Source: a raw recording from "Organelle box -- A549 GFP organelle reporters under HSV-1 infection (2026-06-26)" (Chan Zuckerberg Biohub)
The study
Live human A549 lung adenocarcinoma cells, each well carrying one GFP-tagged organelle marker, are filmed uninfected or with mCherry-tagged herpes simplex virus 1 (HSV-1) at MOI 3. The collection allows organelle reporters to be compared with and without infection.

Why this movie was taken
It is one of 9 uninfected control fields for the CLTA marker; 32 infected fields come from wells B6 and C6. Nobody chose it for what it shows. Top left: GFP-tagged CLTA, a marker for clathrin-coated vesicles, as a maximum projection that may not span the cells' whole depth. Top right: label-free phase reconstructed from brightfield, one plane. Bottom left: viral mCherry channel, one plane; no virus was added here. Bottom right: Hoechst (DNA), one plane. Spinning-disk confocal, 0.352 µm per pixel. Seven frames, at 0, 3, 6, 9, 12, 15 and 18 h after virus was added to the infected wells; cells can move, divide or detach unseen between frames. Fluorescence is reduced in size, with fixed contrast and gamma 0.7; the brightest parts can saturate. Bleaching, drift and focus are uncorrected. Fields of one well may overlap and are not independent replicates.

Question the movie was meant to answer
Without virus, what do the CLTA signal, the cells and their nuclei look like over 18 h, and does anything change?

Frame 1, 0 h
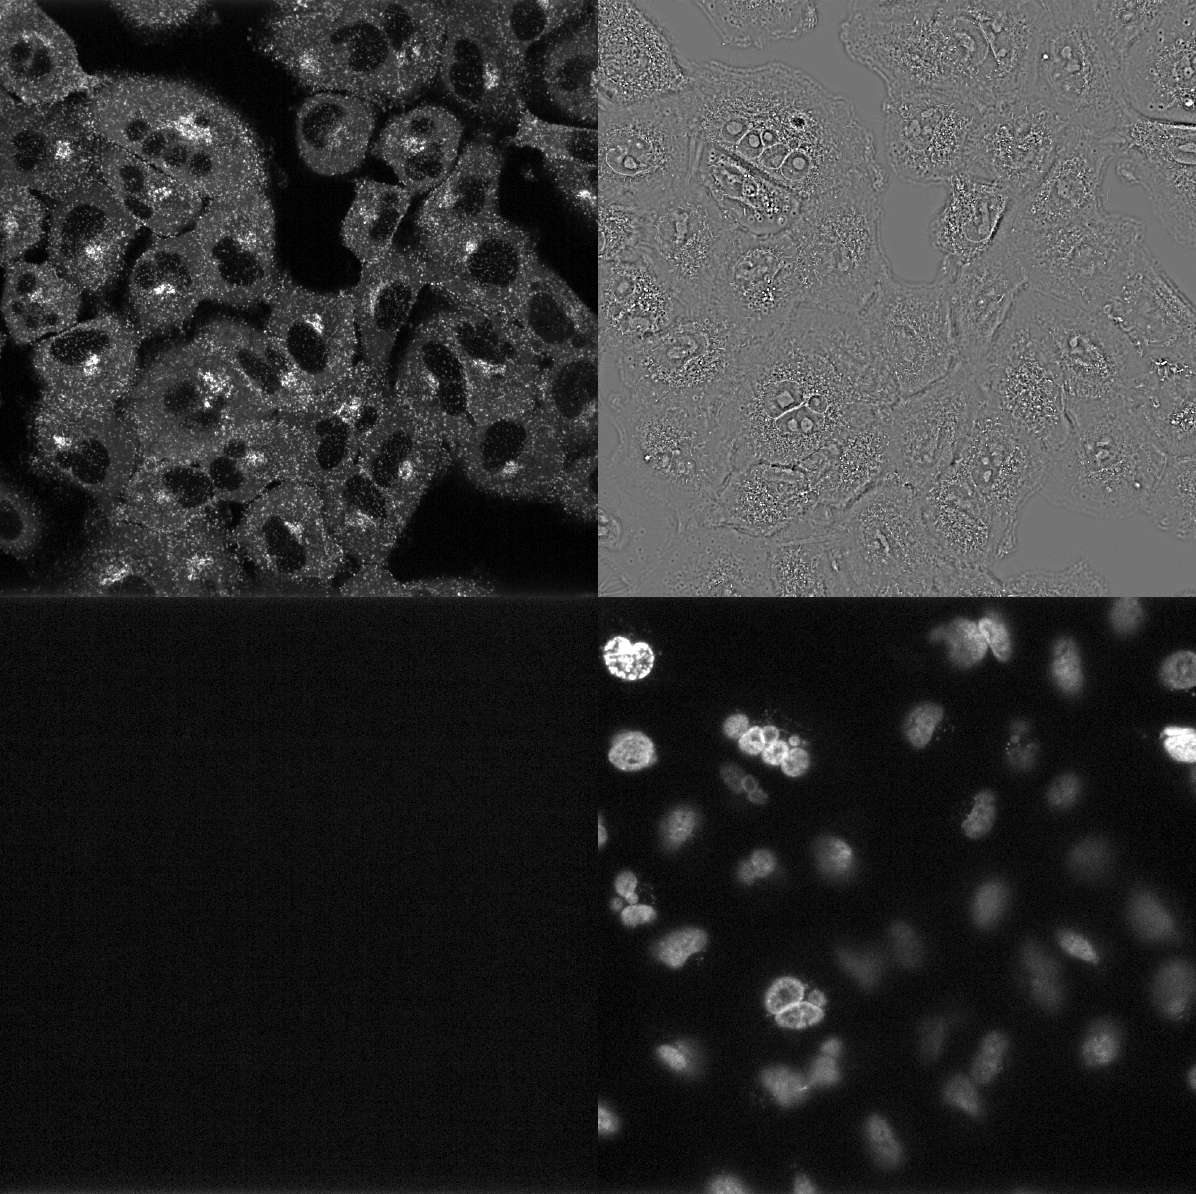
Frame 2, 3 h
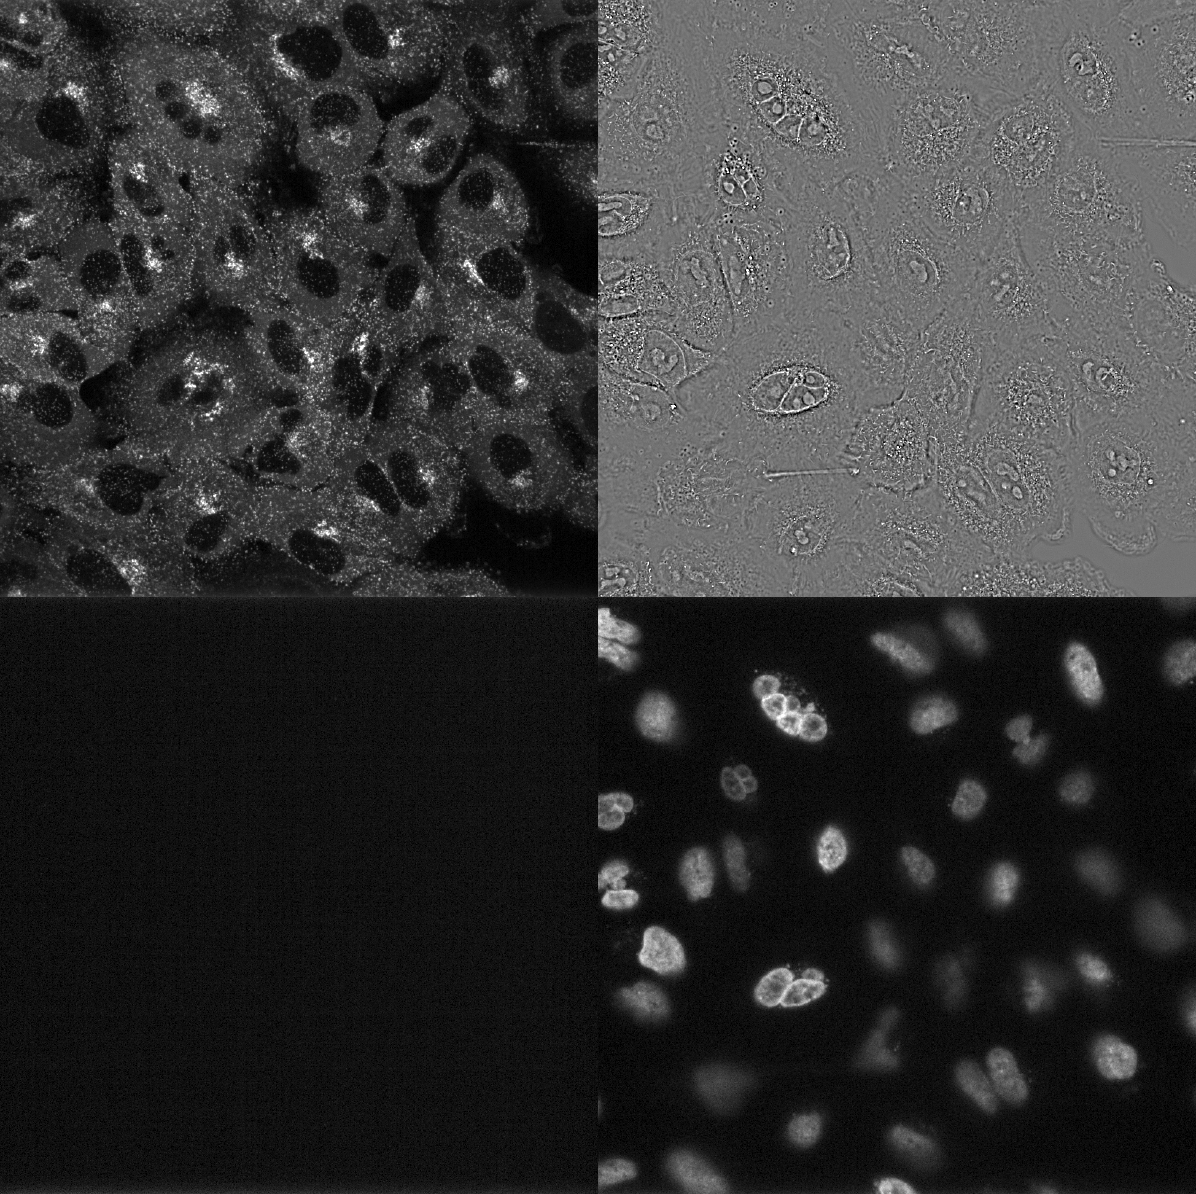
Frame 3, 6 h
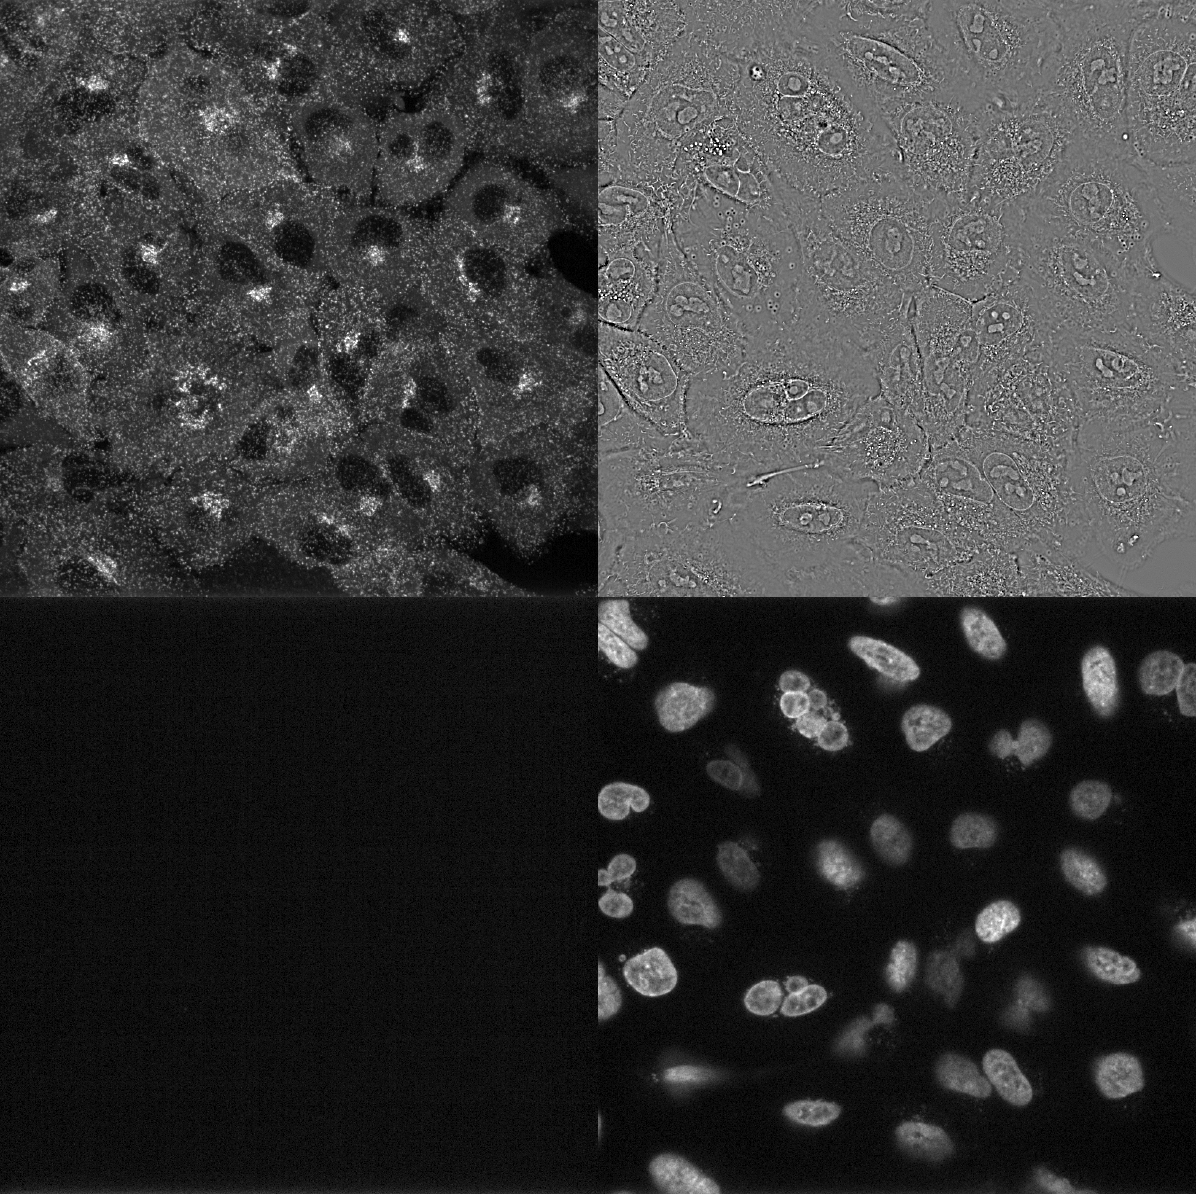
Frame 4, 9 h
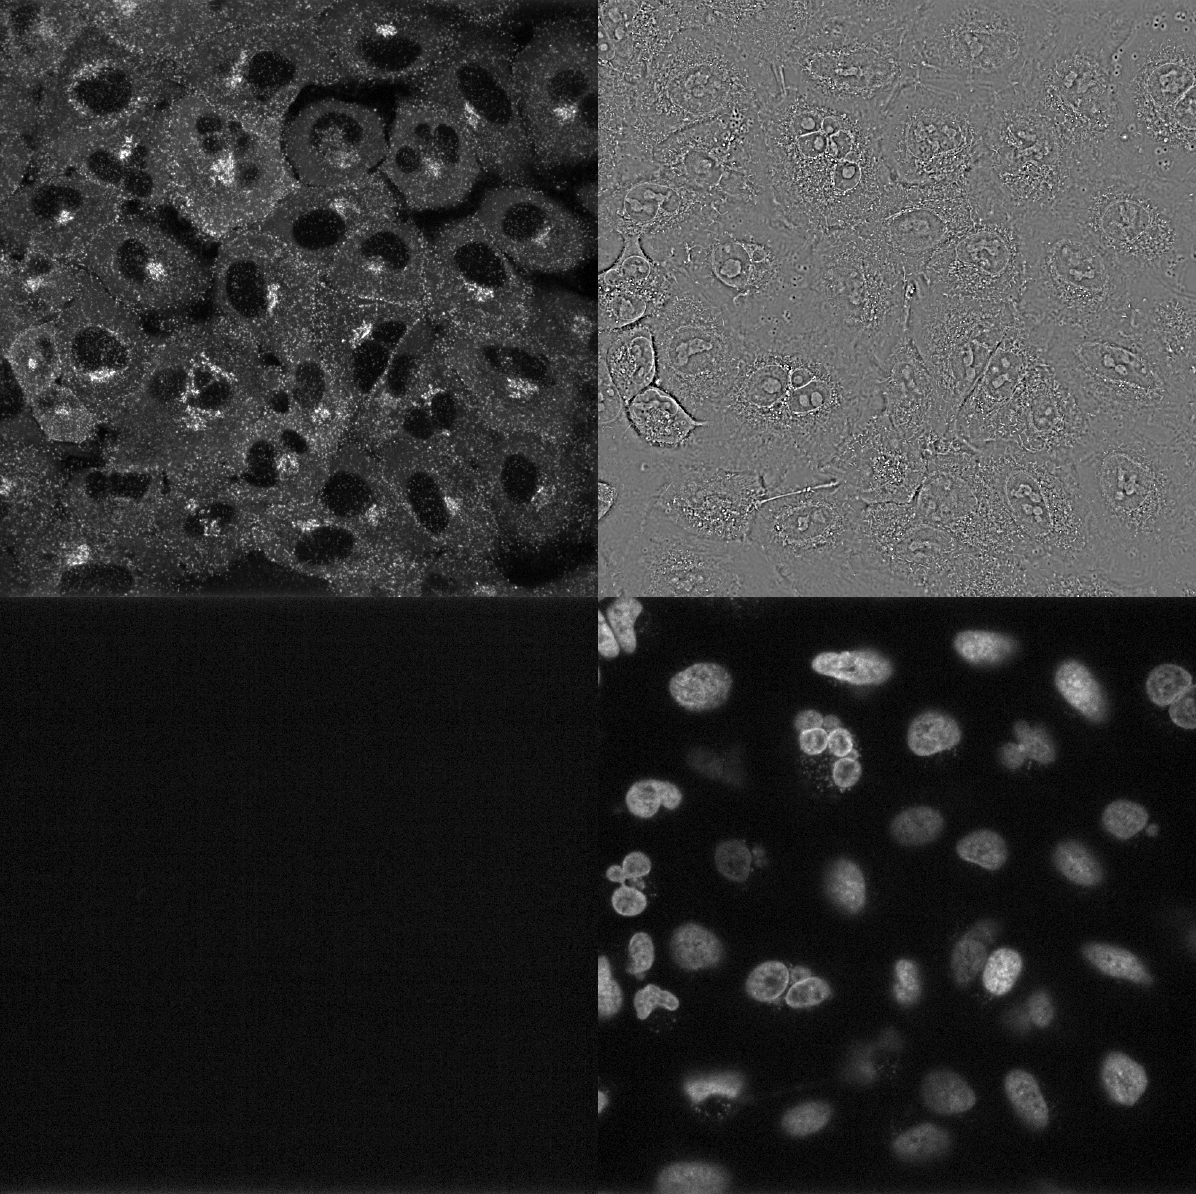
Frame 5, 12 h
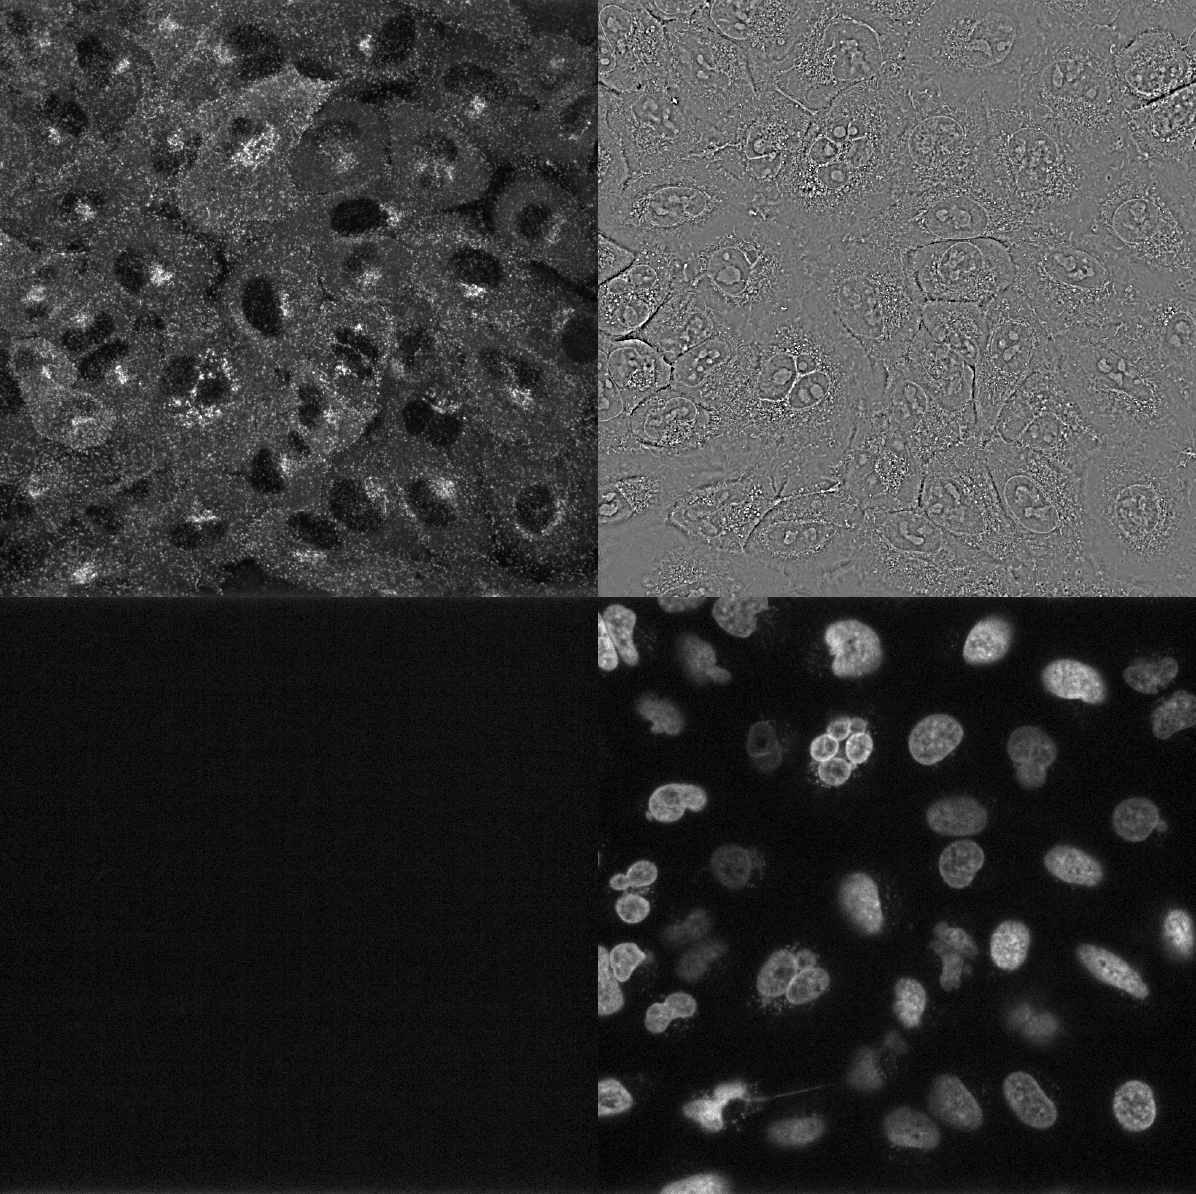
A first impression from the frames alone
In uninfected multinucleate cells, the small nuclei have a Hoechst-bright rim and a paler interior, resembling the chromatin margination scored in HSV-1 infection. Seen: the grouped nuclei look like bright rings with paler centres in most frames, clearest from 0 to 12 h, while most single nuclei are filled more evenly. Established: HSV-1 pushes host chromatin to the nuclear rim, and the notes report such a change in an infected field. Inference: small or micronucleus-like compartments may tether more of their chromatin to the lamina because of their high surface-to-volume ratio, or may have an altered envelope. A rim-based infection score would therefore have false positives that follow multinucleation. The grouped nuclei may also simply sit closer to the Hoechst plane.

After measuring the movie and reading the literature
Grouped nuclei look rimmed mainly through sharper focus
In three uninfected lung cancer cells with several nuclei, the DNA stain does form a paler-centred ring, but much of the contrast with neighbouring nuclei comes from these nuclei being sharper in the single imaged plane, and the remaining excess is small, depends on how it is measured, is not linked to small nuclear size and is usually weaker than the ring seen in herpes simplex virus infection.

The deciding test, a Hoechst z-stack, cannot be run: the archive holds one Hoechst slice. Two measurements came out against a multinucleation effect: a core weighted less to the nuclear centre shrinks the difference to 1.14 v 1.01 (AUC 0.61), and multinucleate cells in two virus-added fields at 3 h, before mCherry, show no excess (8 sharp nuclei, field medians 1.11 and 1.04, against 1.10 for 22 single nuclei).

Healthy nuclei normally keep dense chromatin against the envelope. Late in HSV-1 infection the interior empties of host DNA and that layer becomes a thin, bright shell. The first reader proposed that small nuclei in uninfected multinucleate cells imitate this.

The rings exist in three cells, each with several nuclei in one cytoplasm, but they come and go. The three-nucleus cell falls from about 1.5 at 3-6 h to 0.88 at 18 h as its edges blur; the left cluster strengthens as its edges sharpen.

Much of the contrast follows sharpness. Edges are crisp in 61% of grouped measurements and 18% of main-movie singles, and rim-to-core ratio falls as edges blur (rho -0.83 in 516 single uninfected nuclei). Of sharp singles, 37 of 61 are themselves rimmed. A single plane crossing nuclei at different heights could produce this; so could steeper nuclear walls.

Something remains. Sharp grouped nuclei average 1.28 against 1.03, and 54 of 65 same-frame, edge-matched comparisons favour them. But only 16 of 40 exceed the upper tenth of sharp singles, and all come from three cells. Simulated filled nuclei, alone or touching, never exceed about 0.92, so blur cannot invent the rim; it is stain structure. Nucleolar holes may account for part of the excess. Field A_6_8 repeats it (9 of 10 sharp grouped nuclei); A_6_4 and A_6_6 offer only three.

Small size as the cause is not supported: ratio does not rise as radius falls, and the strongest control rims are in large binucleate cells. Envelope or lamina changes are untested.

The false-positive warning is partly right. At a cut-off of 1.5, 9 of 66 grouped measurements, 2 of 516 uninfected singles and 11 of 20 mCherry-positive late nuclei pass. At 1.75 it is 2 of 66 and 11 of 20, although 3 of 10 sharp A_6_8 nuclei pass too. Profiles also differ: infected, a narrow peak of about 2 near the edge; grouped, a broad shoulder of 1.3.

PMC6832731 already reports chromatin densest near the envelope in uninfected cells. Verdict: real appearance, largely sharpness plus ordinary peripheral chromatin, with a modest, method-dependent and unexplained remainder.

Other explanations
1) Small size / high surface-to-volume ratio. For: sharp grouped nuclei are smaller (radius about 4.8 v 7.7 µm). Against: among sharp nuclei rim does not rise as radius falls (rho +0.27 grouped, +0.19 singles); 15 small, fairly sharp singles have median about 1.00; strongest control binucleate rims are in large nuclei (R 7-9 µm). About 7%.
2) Altered lamina or heterochromatin in some multinucleate cells. For: matched residual, A_6_8. Against: no excess in 8 sharp nuclei of B_6_0 and C_6_12 at 3 h; residual depends on core definition; no lamin or histone marker. About 20%.
3) Light from touching neighbours. For: shared borders are the brightest arcs. Against: outward-facing rays still show the excess, 1.25 (n=30) with a wider 75-degree exclusion; three touching uniformly filled synthetic nuclei gave only 0.80-0.90. About 5% as the source of the residual.
4) Nucleolar or other central holes lowering the core. For: the drop in AUC to 0.61. Against: a small difference remains. About 35% as the main source of the residual.
5) Infection. Against: main-movie mCherry 99th percentile flat at 28-30 grey levels, while B_6_0 rises from 29 to 162. <2%.
6) Gamma or saturation. Against: gamma undone; saturated Hoechst pixels <=0.21%. <2%.

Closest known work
Nearest opened: PMC6832731 (passages). HSV-1 chromatin marginalisation against distance from the nuclear envelope; states that in infected AND non-infected cells chromatin is highest near the envelope. Same: baseline peripheral chromatin without virus. Differs: expansion microscopy, no multinucleate cells in the passages read. Left as new: only a possible, unproven excess in some multinucleate A549 cells.
PMC6199859 (opened, passages): polynucleated giant A549 cells after staurosporine, not in untreated cultures; the passages read give no rim measurement.
PMC5378911, PMC5473834, PMC8673650 (abstracts only): HSV-1 chromatin marginalisation.
PMC4562906 (abstract only): multinucleation in oncogene-induced senescence.
Nine searches found no paper measuring Hoechst rim against number of nuclei per cell.

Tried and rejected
Automated watershed did not split touching nuclei, so groups were hand-seeded. The first ray metric let neighbours and nucleoli in and was replaced. Seed jitter gives 1.21-1.29 v 1.03-1.05. Size as driver: not supported. Neighbour blur: synthetic touching nuclei do not reproduce it. Positive control: rim/core >1.5 in 11 of 20 mCherry-positive isolated nuclei at 15-18 h, 9 of 66 grouped, 2 of 516 uninfected singles; >1.75 in 11/20, 2/66, 1/516, and in 3 of 10 sharp grouped A_6_8 nuclei. Not possible here: Hoechst z-stacks, lamin and H3K9me3 staining, other control wells.

